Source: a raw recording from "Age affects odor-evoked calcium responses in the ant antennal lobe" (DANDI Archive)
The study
The authors image calcium in the antennal lobe of living clonal raider ants (Ooceraea biroi) given general odorants, alarm pheromones or paraffin oil solvent, and ask whether odour coding differs between young, nurse-like ants (about two weeks old) and older, forager-like ants (about two months old).

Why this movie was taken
It is one of many recordings across ants, ages, odours and two concentrations (3% and 48%), not chosen for what it shows, and may be uneventful. A 15-day-old worker (line B; ie1-DsRed, ObirOrco-QF2, 15xQUAS-GCaMP6s) gets 3% 4-methyl-3-heptanone, an alarm pheromone, triggered from 2.4 to 7.4 s. GCaMP6s reports calcium in Orco-positive olfactory sensory axons in the glomeruli. Right lobe; up is lateral, right is anterior (picture may be rotated or mirrored). Top: mean of 4 planes 25-70 µm deep; bottom: 85-130 µm. Left: fluorescence, contrast set separately per row; right: dF/F against the first 3 volumes (dark grey none, brighter a rise, black a fall). Two-photon, 40 volumes, 1.21 s apart, 0-47.18 s; 0.385 µm per pixel. Only 8 of 33 planes are used, so some glomeruli are missed. Planes are aligned in x and y only; depth shifts can cause flicker or mottling, and bleaching slow dimming.

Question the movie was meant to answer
Does calcium in the antennal lobe change around the odour period, and if so where, when and for how long?

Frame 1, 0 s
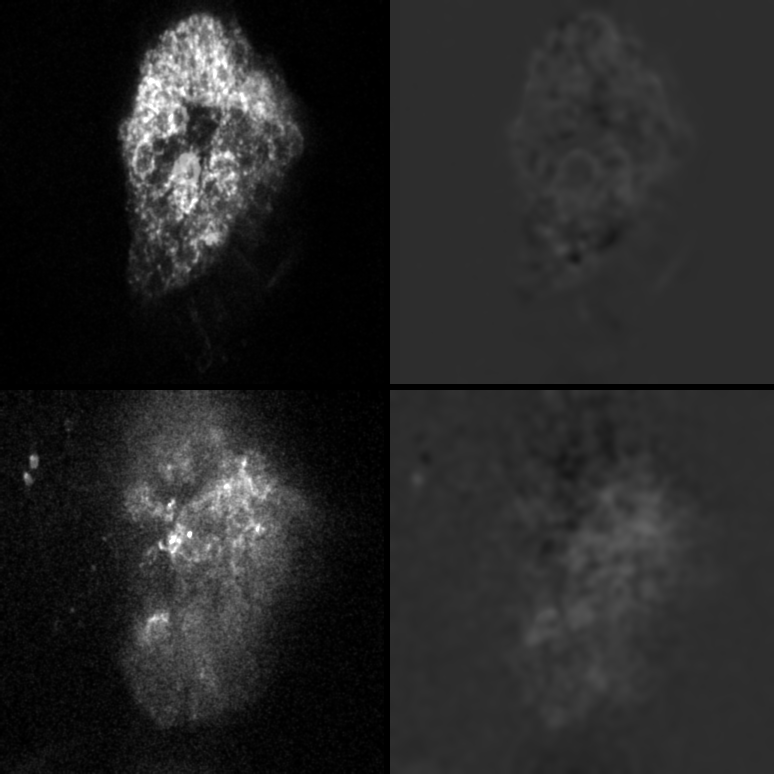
The antennal lobe is at rest, about 2.4 s before 4-methyl-3-heptanone, an alarm pheromone component, is triggered. Olfactory sensory neurons in the antenna send axons here, and those expressing the same receptor generally converge on one glomerulus, where they synapse onto projection and local neurons. Odorant binding to receptor-Orco channels depolarises the neurons. Spikes then open calcium channels in their terminals, so GCaMP6s reports the input each glomerulus receives, not the output of the lobe. Clonal raider ants have roughly 500 glomeruli, and earlier work found that alarm pheromones activate only a few. The test is whether a low dose recruits such a focal set in this young worker.

Resting GCaMP6s already outlines the shallow lobe: axons form bright rims around darker glomerular cores, and one central glomerulus is labelled more solidly. The unlabelled gap beside it probably holds other neuropil or tracts. Deeper, coarse bright strands are probably axon bundles, within tissue blurred by scattering.

No glomerulus stands out as active. The shallow dF/F is faint mottling, and the deep lobe's weak, broad anterior rise beside a lateral fall suggests a depth shift more than firing, especially since this volume contributes to its own baseline.

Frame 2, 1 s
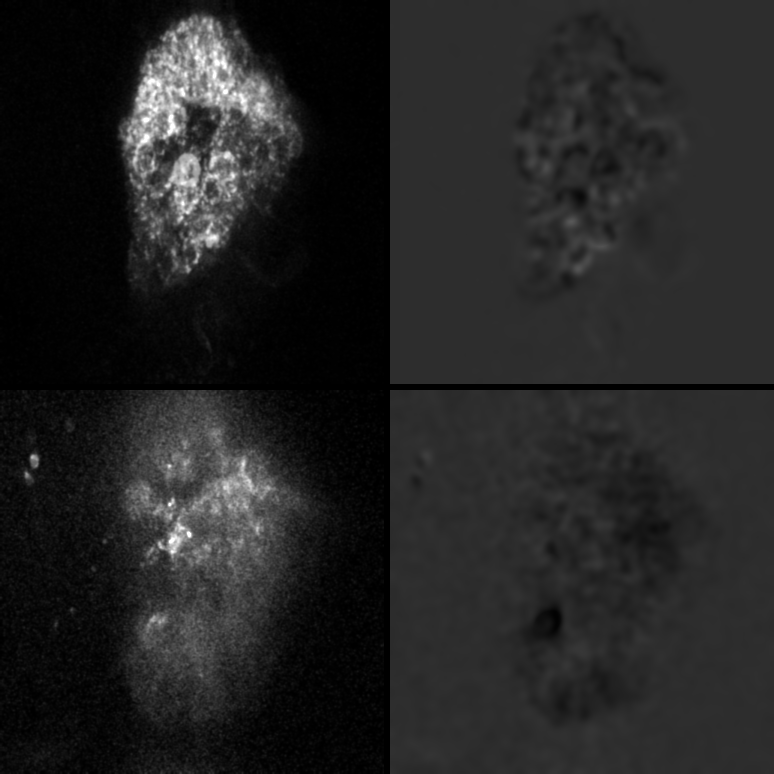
The sensory axons are still in their pre-odour state, with just over a second to go before the pheromone is triggered, and no glomerulus shows a convincing rise in calcium input. In the deep lobe, the faint anterior brightening of the first volume has turned into a similarly broad dimming. A reversal across many glomeruli within 1.2 s supports movement in depth over coordinated firing.

The one focal change is a fall in a posterior-medial deep glomerulus or axon bundle, where the bright cap of labelled axons has faded. Falling calcium after spontaneous spiking could do this, as could the cap slipping out of the sampled planes. I favour slippage, because medial shallow glomeruli show clearer axon rims in the same volume, giving paired light and dark edges in dF/F. This site's brightness is therefore unstable before any odour, so a later change here alone would be weak evidence of a pheromone response.

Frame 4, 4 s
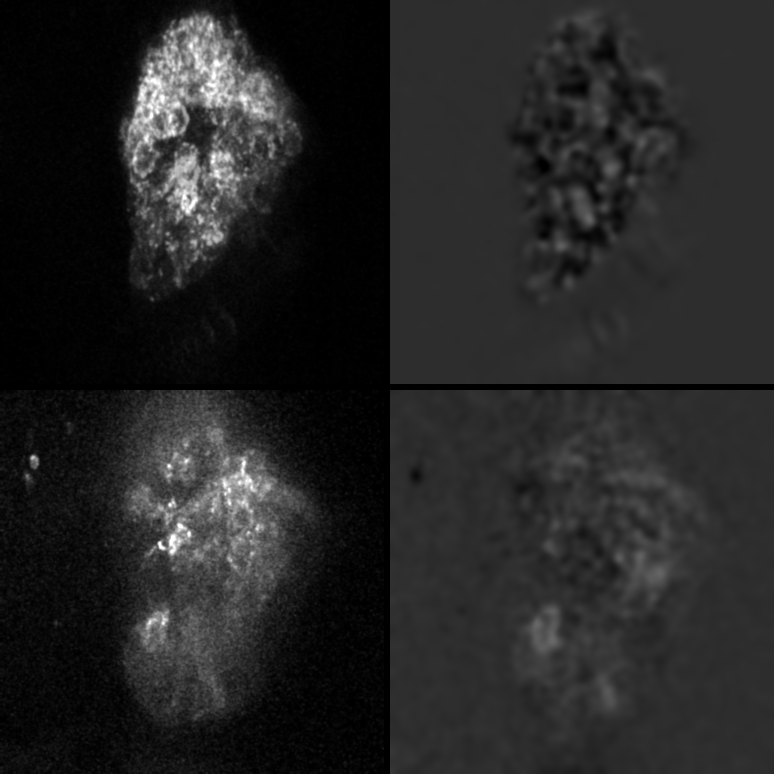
The first volume after the trigger gives no secure sign that the pheromone has driven the sensory axons, only candidates. The deep posterior-medial glomerulus or bundle now exceeds baseline, its labelled axons forming a fuller ring. Receptor-Orco currents could raise terminal calcium within a second, but this cap had already returned by the volume at the trigger, too early for an odour effect. The rise may therefore continue the same slippage in depth.

Displacement also explains the rest of the lobe. Shallow glomeruli show tightly interleaved gains and losses, rims redraw around cores, and the glomerulus just medial to the solidly labelled central one gains signal as neighbours lose it. A small labelled body outside the lobe fades too, though it should not report glomerular input. This is also the first volume not included in its own baseline, which exaggerates mottling.

The deep anterior patch and faint medial streak rise as well. Sustained signal at fixed anatomy would favour odour input; reversal would favour motion.

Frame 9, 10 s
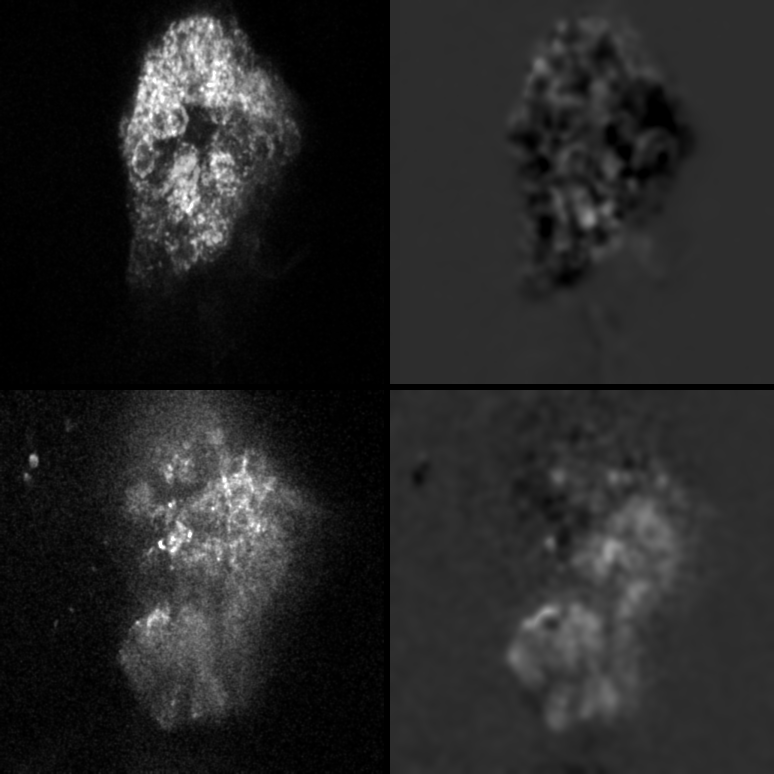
The sensory axons now give the first plausible pheromone response, in the deep lobe and late in the odour period. Medial neuropil wavers 5-11% above baseline from 4 to 6 s, jumps to about 25% at 7 s, eases at 8 s and approaches 30% at 10 s, while the anterior territory climbs steadily to about the same level. A compact strip between them rises by about 50%. Odour reaching the antenna late, then lingering while terminal calcium stays high, could explain this delay and the signal outlasting 7.4 s. In a second trial of this pheromone the same ant's deep medial neuropil also rises from 7 s; in its 3% ethanol trial it does not.

Displacement remains the main alternative. At 10 s the shallow lobe loses its anterior margin, as if labelled axons had sunk into deeper planes, but the deep rise began before that loss. The posterior-medial candidate is less trustworthy: its interior darkened by 5 s, and it is now a bright rim around a dark core, a displacement pattern. A deep lateral patch that rose at 5 s vanished within one volume and only partly returned at 8 s.

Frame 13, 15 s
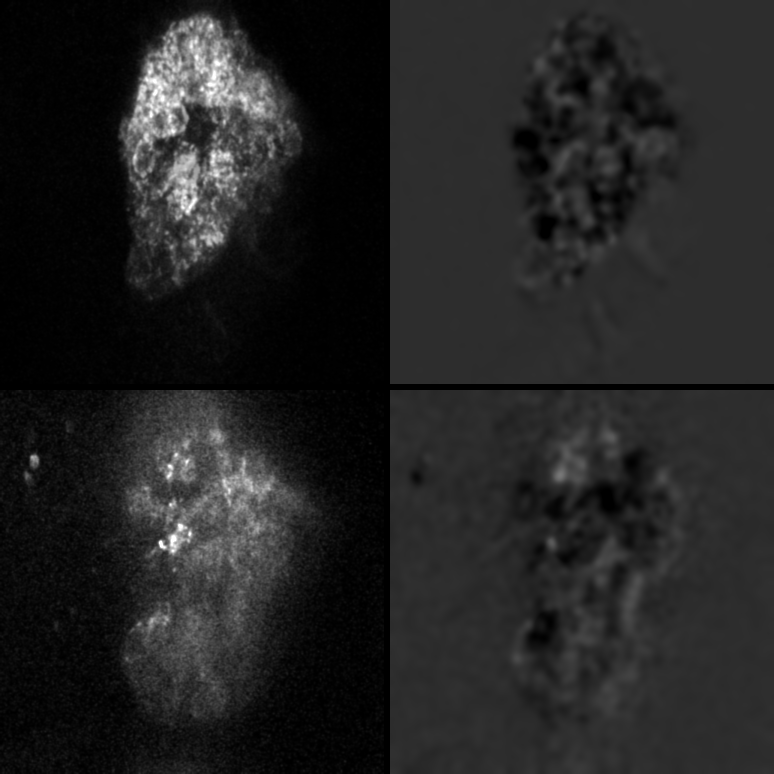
The deep axons hold their raised signal well past the odour, then lose it abruptly. Medial neuropil stays 25-30% above baseline from 10 to 13 s, and the compact strip beside the anterior territory about 60% above; only the broader anterior territory is weakening by 13 s. The shallow anterior and medial margins largely recover by 12 s while this deep gain persists, so shallow axons sinking into deeper planes do not explain it. A sustained calcium rise becomes the better reading for 7-13 s.

By 15 s the medial and anterior signals are at or just below baseline. Clearing odour could let terminal calcium fall, but that alone would not make lateral deep glomeruli brighten in the same volume, after being dim since 11 s, while coarse strands in the anterior territory fade. The posterior-medial site swings from bright to well below baseline too. This exchange of structures fits a shift in depth, which may hide axons that are still active; the compact strip stays about 20% above baseline. Tilt or uneven movement of tissue and a real calcium rise are therefore probably superimposed.

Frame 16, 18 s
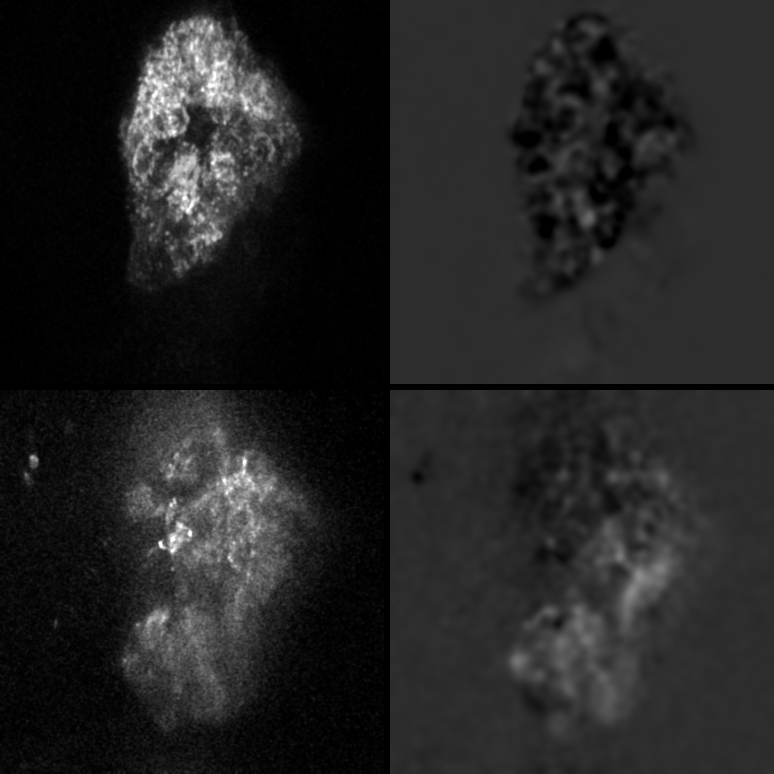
The deep medial and anterior axons regain their signal after a single dim volume, so the loss at 15 s looks like an interruption of one long rise. Medial neuropil is about 20% above baseline at 16 s, eases at 17 s and recovers at 18 s; the compact strip beside the anterior territory climbs back to more than 50%, at the site that was bright before the gap. Residual odour or slow clearing of terminal calcium could keep the signal up about 10 s after the odour ended. Medial and anterior levels are lower than at 10-13 s, as expected of a declining response.

Motion still shapes the picture. Over the same volumes, the lateral deep glomeruli that brightened at 15 s fade and fall below baseline, a seesaw that fits a lobe tilting or shifting in depth. Deep axon strands sharpen, the posterior-medial cap of labelled axons fills out again, and a thin fibre outside the shallow lobe, visible at 16 and 17 s, is gone by 18 s. Some of the recovery is therefore probably a return to the earlier sampling depth. The shallow glomeruli show no convincing late response.

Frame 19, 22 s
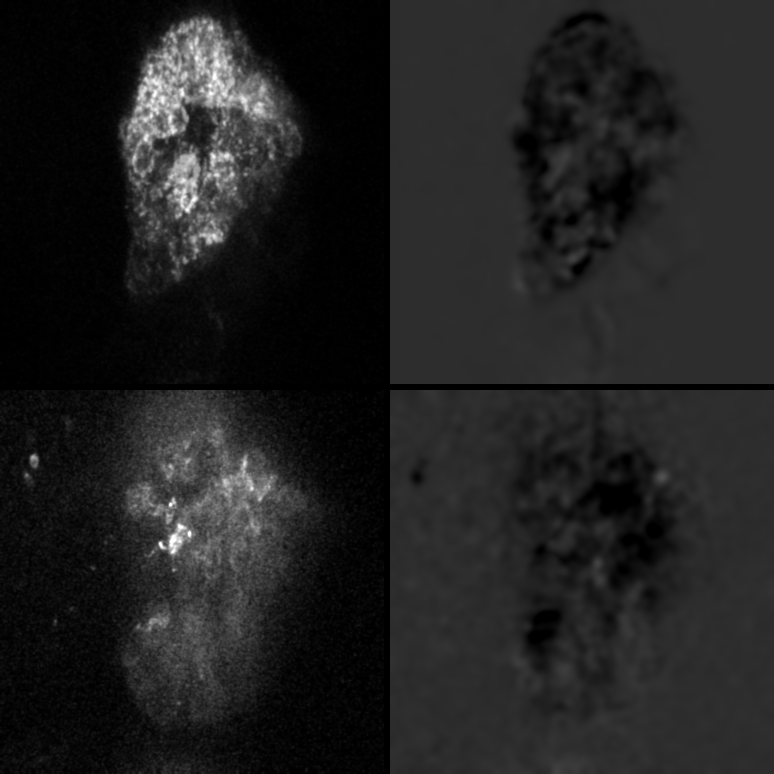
The deep axons now lose their raised signal, ending a rise that began at 7 s and broke off only at 15 s. Medial neuropil falls from about 15% above baseline at 19 s to near baseline at 21 s and just below it at 22 s. The compact strip fades over the same volumes, from roughly 35 to 19% and then slightly below baseline, and by 22 s the broader anterior territory is nearly 20% below. Unlike the one-volume loss at 15 s, this fall is graded and does not reverse within the interval, as expected if odour clears and terminal calcium decays.

Depth movement contributes too. The posterior-medial cap shrinks to a thin strand, leaving a deep deficit, and the fibre outside the shallow lobe reappears from 19 s, so the end of any calcium response cannot be timed exactly. Lateral deep glomeruli do not brighten this time, so the fall is not simply the lateral-medial seesaw. The shallow lobe is below baseline almost everywhere with no compensating gain, and bleaching probably adds to that broad deficit.

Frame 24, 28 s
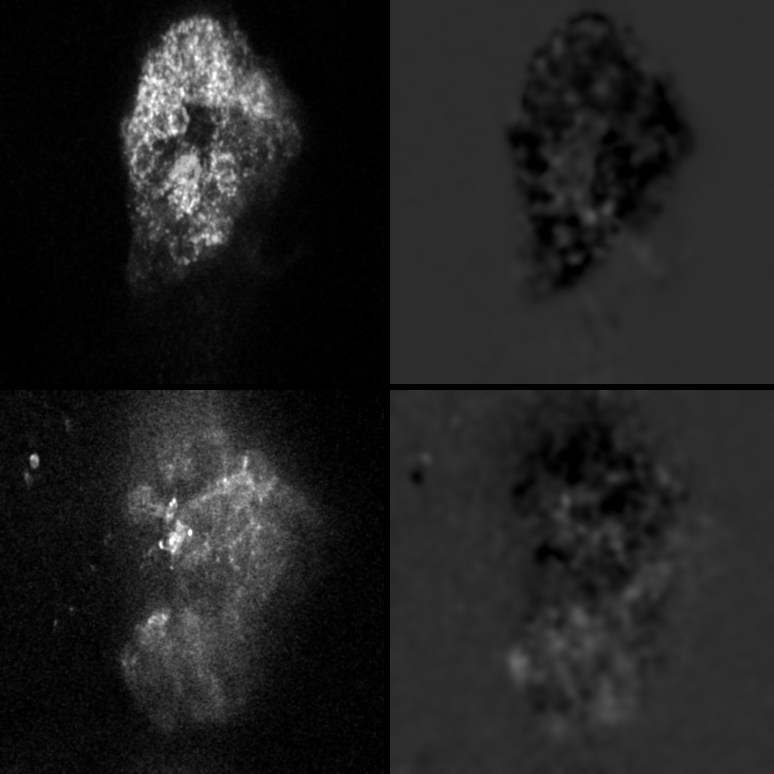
The deep medial neuropil recovers a little, about 20 s after the odour ended, but not to its earlier level. From slightly below baseline at 22 s it builds to about 7% above by 28 s, roughly a quarter of its level at 10-13 s, and the compact strip that was about 60% up then reaches only 10-15%. The anterior territory eases from its deficit without regaining baseline. Lateral deep glomeruli, back near baseline at 25 s, fall well below it by 28 s, restoring the lateral-medial seesaw missing at 22 s. Tilt can therefore produce a modest medial gain without odour, which is a useful measure of how much of the earlier rise it could explain.

Structure changes too: lateral glomerular texture blurs, an oblique axon strand sharpens, and the posterior-medial cap refills, erasing its deficit by 28 s.

One small spot on the posterior edge of the medial neuropil strengthens from 24 s to about 70% above baseline. It was as bright between 7 and 13 s and again at 18 s, so its return without odour suggests edge tissue moving into the planes, though spontaneous firing is possible. The shallow lobe remains mostly below baseline, with its anterior and medial margins dim again.

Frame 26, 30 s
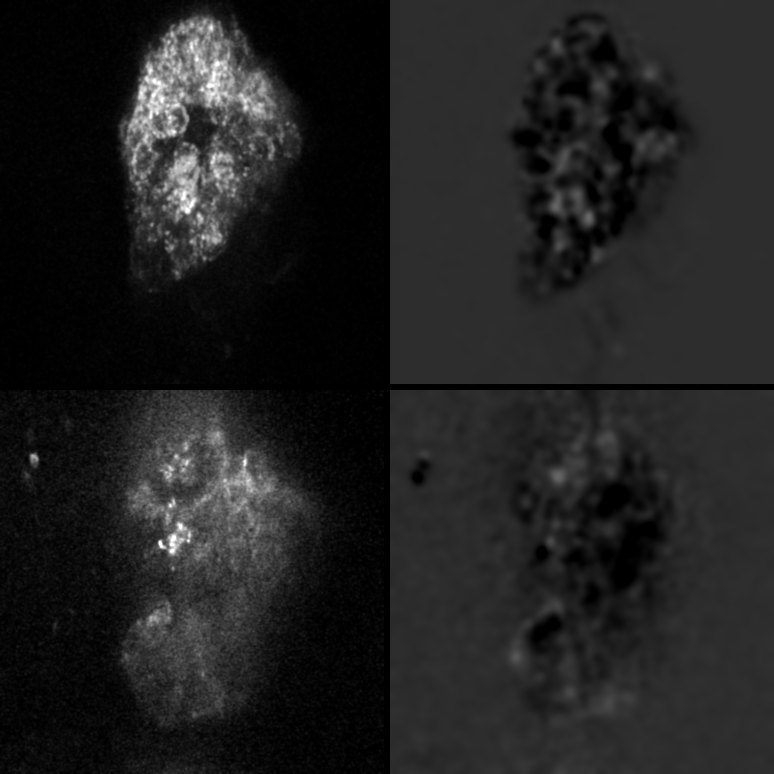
The deep lobe loses its small medial recovery within one volume, and the lateral-medial seesaw swings back as it did at 15 s, now more than 20 s after the odour. By 29 s the medial neuropil is slightly below baseline, the posterior-medial cap has lost its labelled axons and the anterior territory is deeply below baseline. Lateral deep glomeruli recover, and by 30 s one shows a cluster of bright axon terminals that was indistinct at 28 s. Calcium decay could explain the losses alone, but not new terminal structure appearing beside them, so tilt or a depth shift remains the better reading. Because the same combination marked the dim volume at 15 s, it supports reading that volume as movement too.

The shallow lobe follows at 30 s: axon rims sharpen around individual glomeruli, an anterior patch rises above baseline, and gains and losses interleave tightly. The posterior-edge spot nearly vanishes at 29 s and returns as a weaker rim beside the dark cap, which favours displacement over sustained firing. No glomerulus shows a convincing late pheromone response.

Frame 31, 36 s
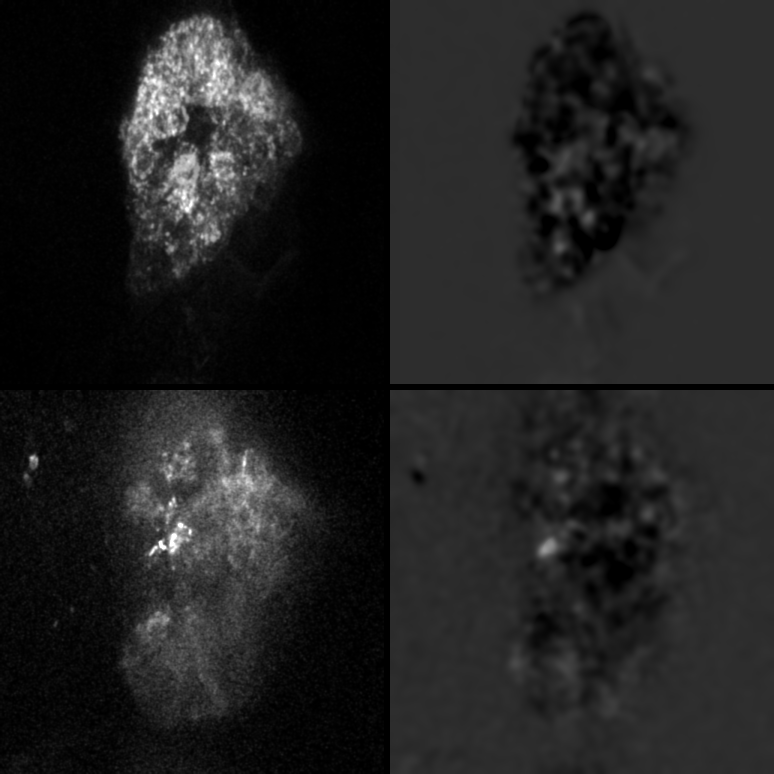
A deep axon bundle along the posterior side of the lobe produces a compact focal rise, but about 27 s after the odour ended, so it is a poor candidate for a pheromone response. The site lies beside a spot that was below baseline until 33 s, turns faintly positive at 34 s and strengthens through 35 and 36 s. As it does, the coarse bright strand gains an arm reaching posteriorly. Spontaneous spiking could light up a previously dim branch, but a bundle sliding into the sampled planes explains both the new shape and the loss beside it.

The rest of the lobe still behaves like shifting tissue. The anterior and posterior-medial deficits shrink by about half by 33 s, deepen sharply at 34 s, then ease unevenly by 36 s. Shallow axon rims lose definition, and a bent fibre shows up outside the lobe. Most shallow glomeruli remain below baseline, probably partly from bleaching.

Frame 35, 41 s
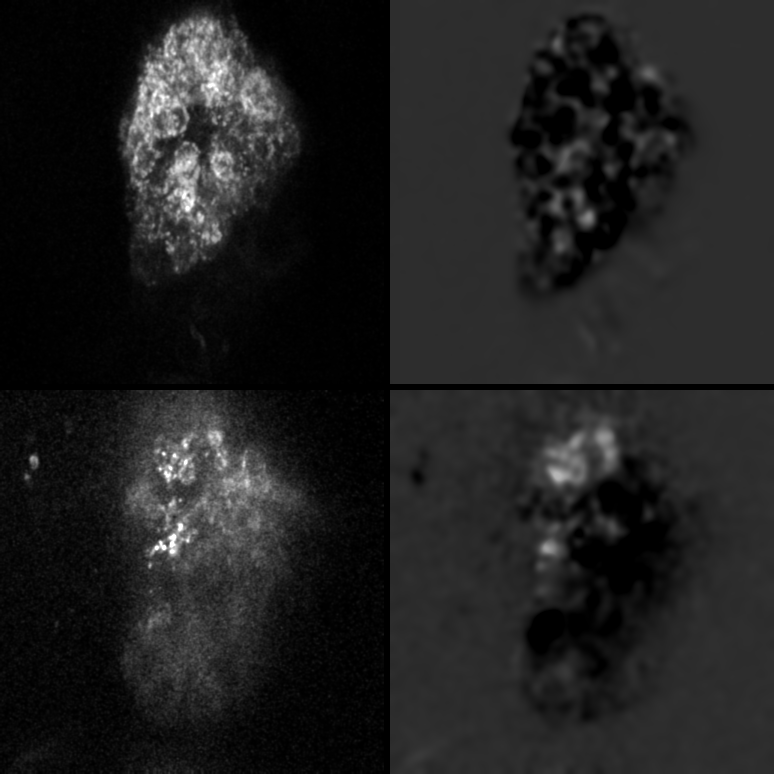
The lateral deep glomeruli produce their strongest rise of the recording within one volume at 41 s, about 34 s after the odour ended, so a delayed pheromone response is unlikely. From 36 to 40 s these glomeruli show only weak spots; then a cluster of axon terminals brightens sharply and a neighbouring glomerulus gains a bright margin. Spontaneous, synchronous spiking could raise calcium this fast. Yet the anterior territory falls to a deep deficit and the posterior-medial cap fades in the same volume, while shallow axon rims sharpen around glomeruli. That combination repeats 30 s, so tilt or a depth shift still fits better. The anterior and posterior-medial losses also deepened at 39 s and eased at 40 s without a strong lateral gain, so the movement is not one fixed seesaw.

The posterior bundle stays above baseline throughout, peaking at 38 s and then settling somewhat lower as its strand breaks into separate puncta. This persistence suggests slower drift beneath the rapid swings, though sustained firing cannot be excluded.

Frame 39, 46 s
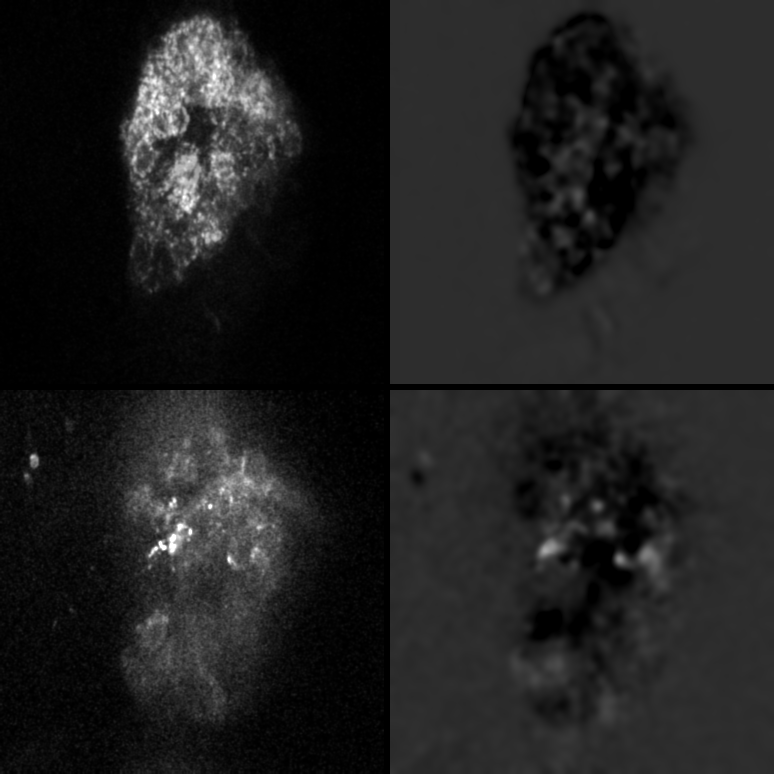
The lateral deep glomeruli lose their late rise quickly, giving up about three-quarters or more of it by 42 s, lingering only weakly at 44 s, reaching baseline by 45 s and dropping below it by 46 s. GCaMP6s can decay within about a second after isolated spikes (in mouse sensory neurons, about 0.7 s time constant; PMC5898788), so a brief burst could explain the first drop. However, the terminal cluster also loses its distinct puncta while other labelled structures emerge, so tissue leaving the sampled depth fits better.

In the anterior territory, the broad deficit breaks up, and two compact axon sites near its medial edge brighten from 44 s, the more anterior one levelling off by 45 s while the other keeps rising to 46 s. Spontaneous firing is possible, but they appear as new puncta beside a persistent loss. The posterior-medial cap partly refills into a glomerulus-like ring, and a thin fibre appears in the medial neuropil. Shallow mottling softens at 46 s, though the lobe stays mostly below baseline.

The posterior bundle remains raised, its puncta rejoining into a strand. Nearly 39 s after odour offset, none of these changes supports a pheromone response.

